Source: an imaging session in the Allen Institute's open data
# Running amplifies somatostatin cells' responses to pictures, and a shift of the eye can change their favourite

A somatostatin interneuron in this mouse's visual cortex had one favourite picture when the animal ran and another when it stood still. That looks like behavioural state retuning an inhibitory circuit. It appears instead to be two separate events that usually happen together. Running multiplied the somatostatin cells' responses to flashed pictures nearly threefold and left their preferences largely alone. The eye also shifted with running, and in about half the cells the preferences clearly changed with it.

The same cells had two other notable habits. They brightened more for the second flash of a picture than for the first. And most gave their strongest responses only in the last five minutes, when a film replaced the still pictures. All of this comes from nine cells in one session, so it describes these cells well and their class only tentatively.

## The circuit and the experiment

Somatostatin (Sst) cells are one of the main inhibitory classes of the cortex. Other work has shown that they collect excitation from nearby pyramidal cells and return inhibition to pyramidal dendrites. They are themselves inhibited by VIP interneurons, which are active during running. Sst activity is therefore a rough guide to how much dendritic inhibition a patch of cortex is calling up.

The mouse was a six-month-old male whose Sst cells made the calcium indicator GCaMP6f. Five cells were followed in primary visual cortex (V1), 232 µm deep, and four in the neighbouring lateromedial area (LM), 218 µm deep; a few other labelled cells in view were not measured. Both depths correspond to layer 2/3. Each cell was sampled about 11 times a second. Responses are given as percentage brightening, which background light makes an underestimate.

The mouse had been trained to report changes in a stream of pictures, but on this day the reward spout was withdrawn and it only watched. The eight natural pictures were fairly new to it, seen in just one earlier session. A picture was flashed for 250 ms every 750 ms, typically about twelve times, before another took over. The hour held 356 changes and 188 omitted flashes. Five minutes of grey screen came before and after, followed by ten showings of a 30-second film.

The animal's behaviour made the session unusually informative. It alternated throughout between fast running, typically 47 cm/s, and standing still. It ran during 54% of the flashes and stood during 42%, so every picture was seen many times in both states. The eye and pupil could be followed for the first 46 minutes of pictures, and the starts and stops described below come from that period.

## 1. Each cell responds strongly to only a few pictures

All nine cells distinguished the pictures (each p < 0.001 against shuffled picture labels). Eight responded clearly, brightening by 4 to 36% for their best picture. The ninth, in LM, reached less than 2% and is left out of the averages below.

In each cell only one to three of the eight pictures evoked at least half the best response. These are called its effective pictures here. In the eight clear responders, the best picture gave 2.6 to 6.8 times the mean response to the other seven. The pattern was stable, correlating at 0.87 to 0.97 between the first and last twenty minutes.

The cells also tended to agree. Four of the five V1 cells responded strongly to the same picture. Across the eight cells, the most effective picture drew on average 71% of each cell's maximum and the least effective drew 7%. The activity recruited in these Sst cells thus varied about tenfold from one natural scene to another. A likely reason is that neighbouring Sst cells sum overlapping pools of pyramidal cells, all looking at the same part of the picture.

## 2. Running nearly triples the response, and the gain ends with the run

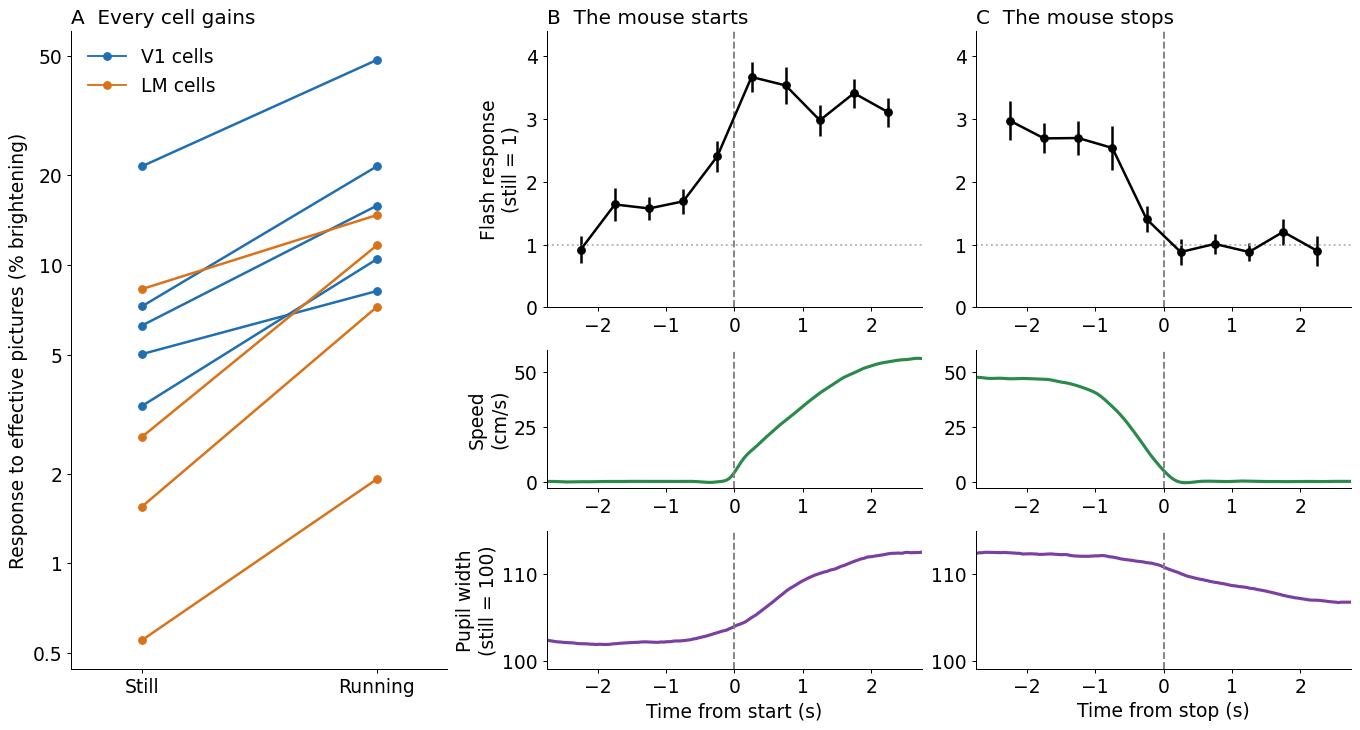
Every cell responded more strongly when the mouse ran (panel A). The gain for effective pictures ranged from 1.6 to 4.7, and for the cells together it was 2.7 (95% interval 2.4 to 3.0). It was present in both areas and in each third of the hour. It had levelled off by moderate speeds: responses above 50 cm/s were only 1.07 times those at 25 to 40 cm/s, a difference within chance.

The gain came and went quickly, slightly ahead of the legs. Over 92 starts, the response was already about 1.6 times its standing level a second before the wheel moved. It reached 3.7 times within the first half-second of running, long before the mouse reached full speed (panel B). Over 97 stops, it fell from 2.8 times the standing level to 1.4 while the mouse was still braking, and was 0.9 in the first half-second after the halt (panel C). The pupil at that moment was still 10% wider than its standing average.

The slow arousal that the pupil reports therefore explains little of the gain. At matched pupil size, running still multiplied responses by 2.5. In the standing mouse, a large pupil gave only 1.2 times the response of a small one. At matched eye position the running gain was 3.1.

Running alone did almost nothing. In front of the grey screen it shifted each cell's brightness by about 1.5 percentage points at most, upward in some cells and downward in others. This also argues against brain movement as the source of the gain.

Stronger visual responses in Sst cells during running are known (Pakan and colleagues, eLife, 2016; Dipoppa and colleagues, Neuron, 2018). They contradict the simplest circuit model, in which running excites VIP cells and so silences Sst cells. Dipoppa and colleagues also found that running raised most Sst cells' activity on a grey screen, which these dim cells did not show. The probable mechanism here is that running amplifies the visually driven excitation reaching Sst cells by more than it adds inhibition. The timing points to a signal tied closely to movement or its preparation, but the recording cannot identify its source.

## 3. A shift of the eye can change the favourite picture

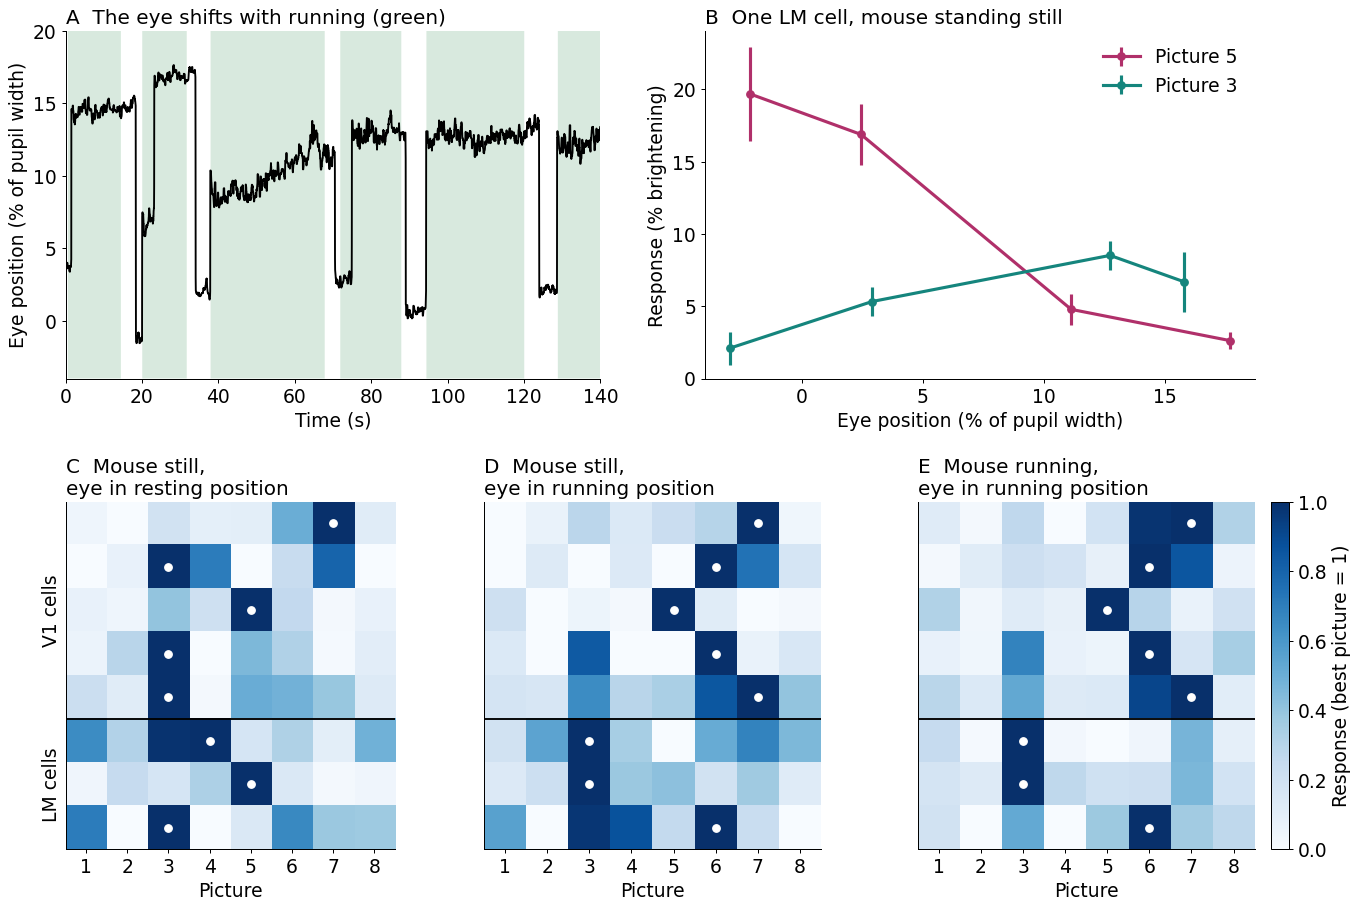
The eye favoured two horizontal positions, separated by about an eighth of the pupil's width (panel A). It occupied one of them, the resting position, during 42% of standing flashes but only 5% of running flashes. When the mouse set off, the eye jumped towards the other position on 65% of starts and away from it on 9%. After a stop it often stayed in this running position for seconds. That delay separates the effect of the eye from the effect of the legs.

The clearest case was the LM cell from the opening (panel B). With the mouse standing and the eye in the resting position, it brightened by 19% for picture 5 and by 3% for picture 3. With the mouse still standing but the eye in the running position, it gave 3% for picture 5 and 8% for picture 3. Median pupil size was the same in the two conditions, and the reversal appeared both early and late in the session. A change of focus or overall excitability could not push two responses of one cell in opposite directions.

The lower panels show all eight cells, one per row, with a dot on each best picture. In the standing mouse, the best picture differed between eye positions in six cells (C against D), though some are near ties and noise alone would change about two. Four cells showed a firm change for at least one picture. Running with the eye in the same position left the best pictures in place (D against E), except that in one V1 cell it lifted a weak picture level with the favourite (top row).

The whole pattern of preferences behaved the same way. Between independent sets of trials it correlated at 0.68 to 0.76 when nothing differed in the standing mouse, at 0.67 when only running differed, and at 0.36 when only eye position differed. Knowing the eye's position improved the prediction of held-out responses in all eight cells. The improvement was modest, 0.6 to 5.6% of the flash-to-flash variance, and two V1 cells kept their favourite wherever the eye pointed.

The likely explanation is that a shifted eye places different features over the cell's receptive field. If so, these Sst cells are sensitive to fairly local detail, despite pooling many inputs. Receptive fields were not mapped, so a direct eye-position signal cannot be excluded.

## 4. The second flash beats the first

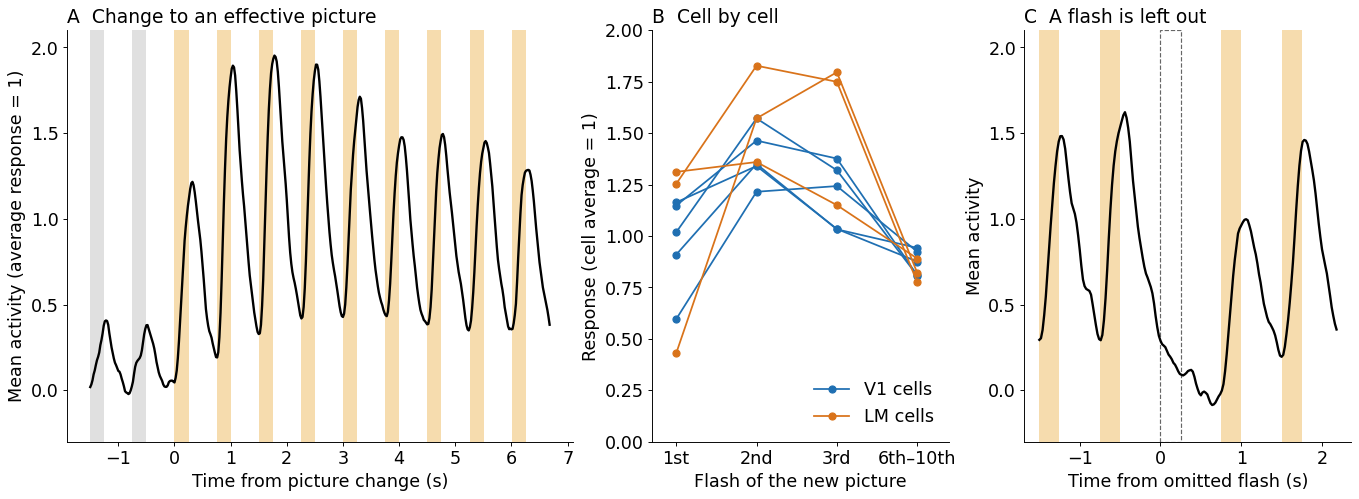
Many visual neurons respond most to a stimulus when it first appears. These cells peaked one or two flashes later (panels A and B, with flashes shaded). After a change to an effective picture, the second flash evoked 1.49 times the response to the first (95% interval 1.34 to 1.67). All eight cells went in this direction, five of them significantly on their own. The ratio was 1.49 during running and 1.47 during standing, and lay between 1.48 and 1.52 in each third of the hour.

The response then declined. By the sixth to tenth flashes, roughly four to seven seconds after the change, it was 59% of the second response, or about 70% after allowing for the fading calcium signal on which late flashes ride. The Sst signal thus marked a new picture with a delayed swell lasting two to three seconds.

Part of the rise may belong to the indicator, which brightens more steeply when calcium is left over from the previous flash. Its share is unsettled: among flashes starting from near-resting brightness, the ratio ranged from 0.9 to 1.5 depending on how rest was judged. In V1, the first flash also tended to be larger when a different effective picture had preceded it. The boost may therefore reflect any recent activity, without a memory for the particular picture.

If firing itself rises, two mechanisms are plausible. Excitatory synapses onto Sst cells strengthen with repeated use, as Pala and Petersen (Neuron, 2015) showed in the barrel cortex of anaesthetised mice. They used much faster trains, however, and the effect would here have to survive a half-second gap. Alternatively, VIP cells, which unfamiliar pictures drive in this task (Garrett and colleagues, eLife, 2020), might hold Sst cells back on the first flash. Either would give a new scene a brief passage through the cortex before dendritic inhibition peaks. That function is a guess.

## 5. A missing flash evokes nothing

When an expected flash was left out, none of the nine cells became more active (panel C above). Their brightness decayed with a time constant of about 0.3 s, to the grey-screen level or slightly below it.

The longer pause did not refresh the cells either. The rise evoked by the next flash was 0.98 times the usual one, or 0.73 times after allowing for the fading calcium signal on which ordinary flashes ride. That fits input which needs recent use to stay strong, though an indicator that had lost its leftover calcium would do the same.

No picture significantly suppressed any cell, across all 72 pairings. The cells were so quiet between flashes, though, that inhibition would have been hard to see. These Sst cells showed no sign of expectation and followed what was on the screen. That need not set them apart from VIP cells, which ramp up during omissions of familiar pictures but do little when novel ones are omitted (Garrett and colleagues, 2020).

## 6. The film reveals far stronger responses

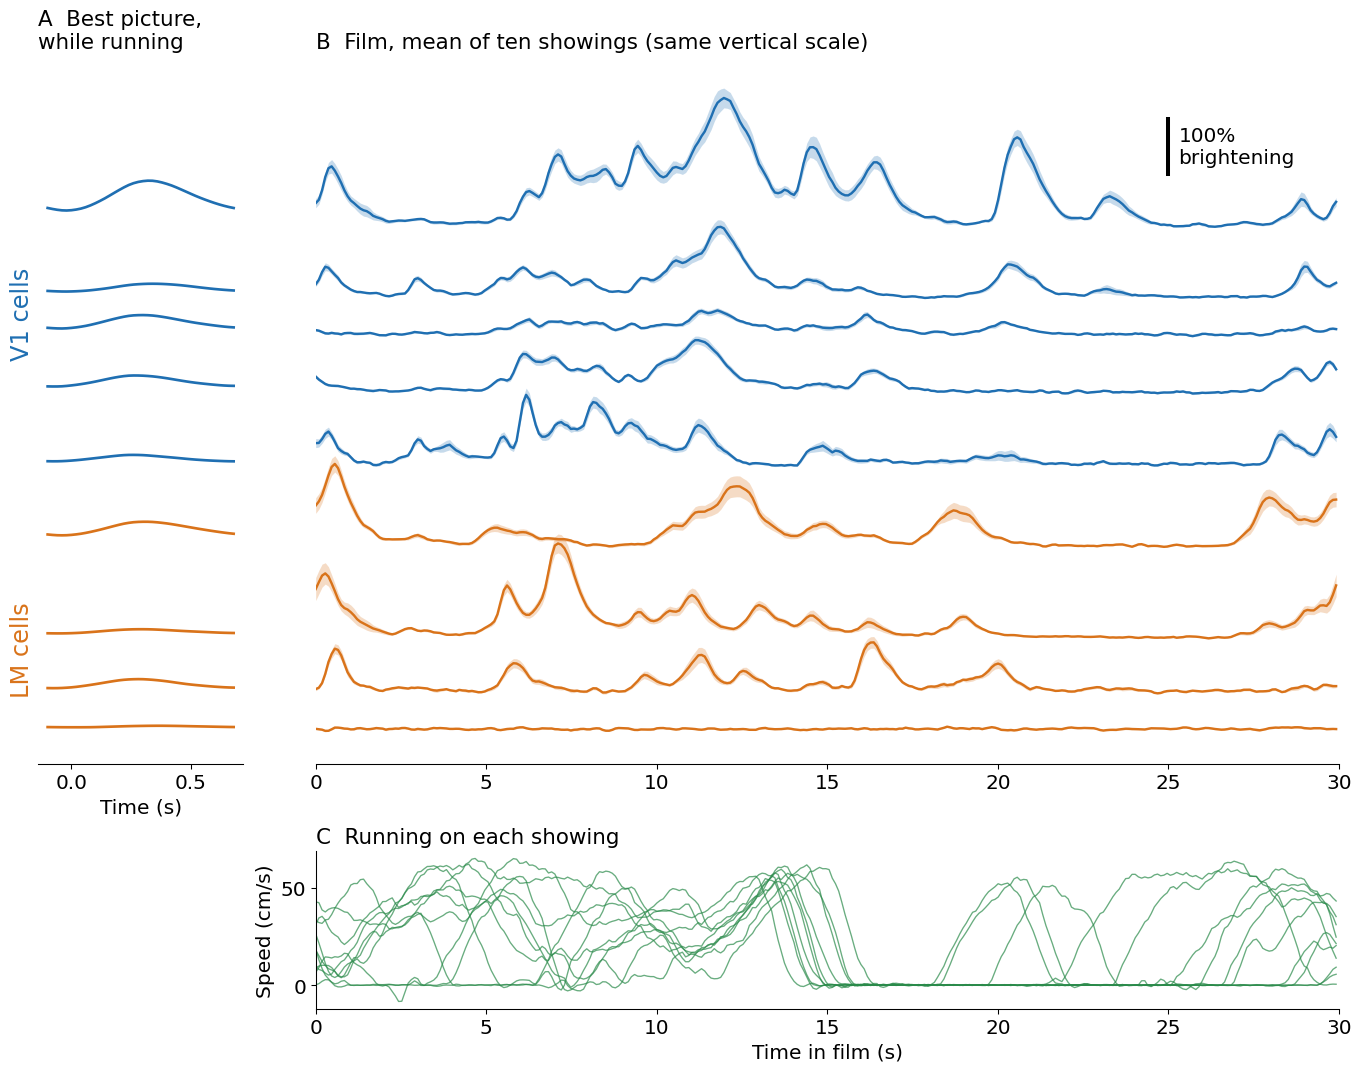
Seven of the eight cells responded much more to their best moment of the film than to their best picture, even when the picture was shown during running (panels A and B). Film peaks, located on half the showings and measured on the rest, had a median of 123% brightening. Picture peaks had a median of 25%. The median ratio was 4.0, with a range of 0.8 to 13. One LM cell that peaked at 12% for pictures reached 160% in the film. Judged on pictures alone, it would have seemed barely visual.

The film responses were dependable. Single showings correlated with one another at 0.61 to 0.84, against at most 0.21 when shifted in time. All eight cells fell quiet together about 25 seconds into the film. Slow drift does not account for the film's advantage, since the ratio was 4.3 against the last twenty minutes of pictures alone.

Continuous, moving input may suit these cells because it keeps their strengthening synapses in use. But calcium also accumulates during longer responses, and the film offers many more scenes than eight. The difference in firing rate may well be less than fourfold.

Unexpectedly, the film also organised the mouse's behaviour (panel C). On all ten showings the animal was running between seconds 13 and 14, and on all ten it stood still from just after second 16 until second 18. Its speed correlated across showings at 0.30, higher than in any of 2,000 time-shifted comparisons. The cells were not merely echoing this routine: one LM cell gave its largest response while the mouse stood.

The film also supplies the main result against a universal running gain. At the moments when the mouse ran on some showings and stood on others, running raised activity in only four of the eight cells, with ratios from 0.75 to 1.84. Ten showings are few, and eye position could not be tracked reliably by then. Still, the near-threefold gain is established only for flashed pictures.

## 7. Neighbours respond alike to the film, and V1 has no detectable lead over LM

The five V1 cells had similar film responses, with a mean correlation of 0.61 between pairs. The figure was 0.31 within LM and 0.35 between the areas. Within V1, similarity fell with distance (rank correlation −0.77, p = 0.02), a trend from only ten pairs that leans on one outlying cell.

Flash-to-flash fluctuations that stimulus and behaviour left unexplained were weakly shared. They correlated at 0.10 within V1, 0.04 within LM and 0.05 between the areas, and in V1 they too weakened with distance. Both patterns fit cells that draw on overlapping local inputs across a map of visual space.

Shared film responses did not guarantee shared picture preferences. One V1 cell matched its two nearest recorded neighbours at almost 0.8 during the film, yet its picture preferences were unrelated to theirs (−0.13 and −0.25). Picture similarity showed no significant fall with distance. Perhaps large movements in the film drive the local pool together, while still pictures expose each cell's particular inputs.

The cells also differed in speed. Two V1 cells reached half their peak about 120 ms after an effective picture appeared, and the other three at about 145 to 165 ms. The three clear LM responders fell in between, at about 135 to 150 ms. The picture mattered as much as the cell, shifting a single cell's delay by up to about 50 ms. Both areas averaged about 140 ms, though so few cells and so slow an indicator could hide a short lead of V1 over LM.

The faint ninth cell stood apart. It reached half its peak only at about 270 ms, around the time the picture vanished, and showed no response to the film. It could be a different kind of Sst cell, but a single cell barely brighter than its surroundings cannot establish that.

## What the session adds up to

The running gain and the second-flash effect belonged to the cells, not to the glow of surrounding tissue or to the little screen light that reached the microscope. Over the hour some cells' responses halved and others nearly doubled, but largely in step with their resting brightness (correlation 0.83). This suggests drifting focus and gives no evidence of learning. With no familiar pictures and no task on this day, the effects of novelty and engagement remain untested.

In this passive mouse, Sst activity depended on the picture, where the eye pointed, whether the animal was running, and what the last few seconds had contained. It was greatest for the right scene, during running, just after that scene had first appeared, and greater still during a film. If these calcium signals translate into transmitter release, pyramidal dendrites receive the most inhibition from these cells when visual drive is strong and sustained, and little when the screen is blank.

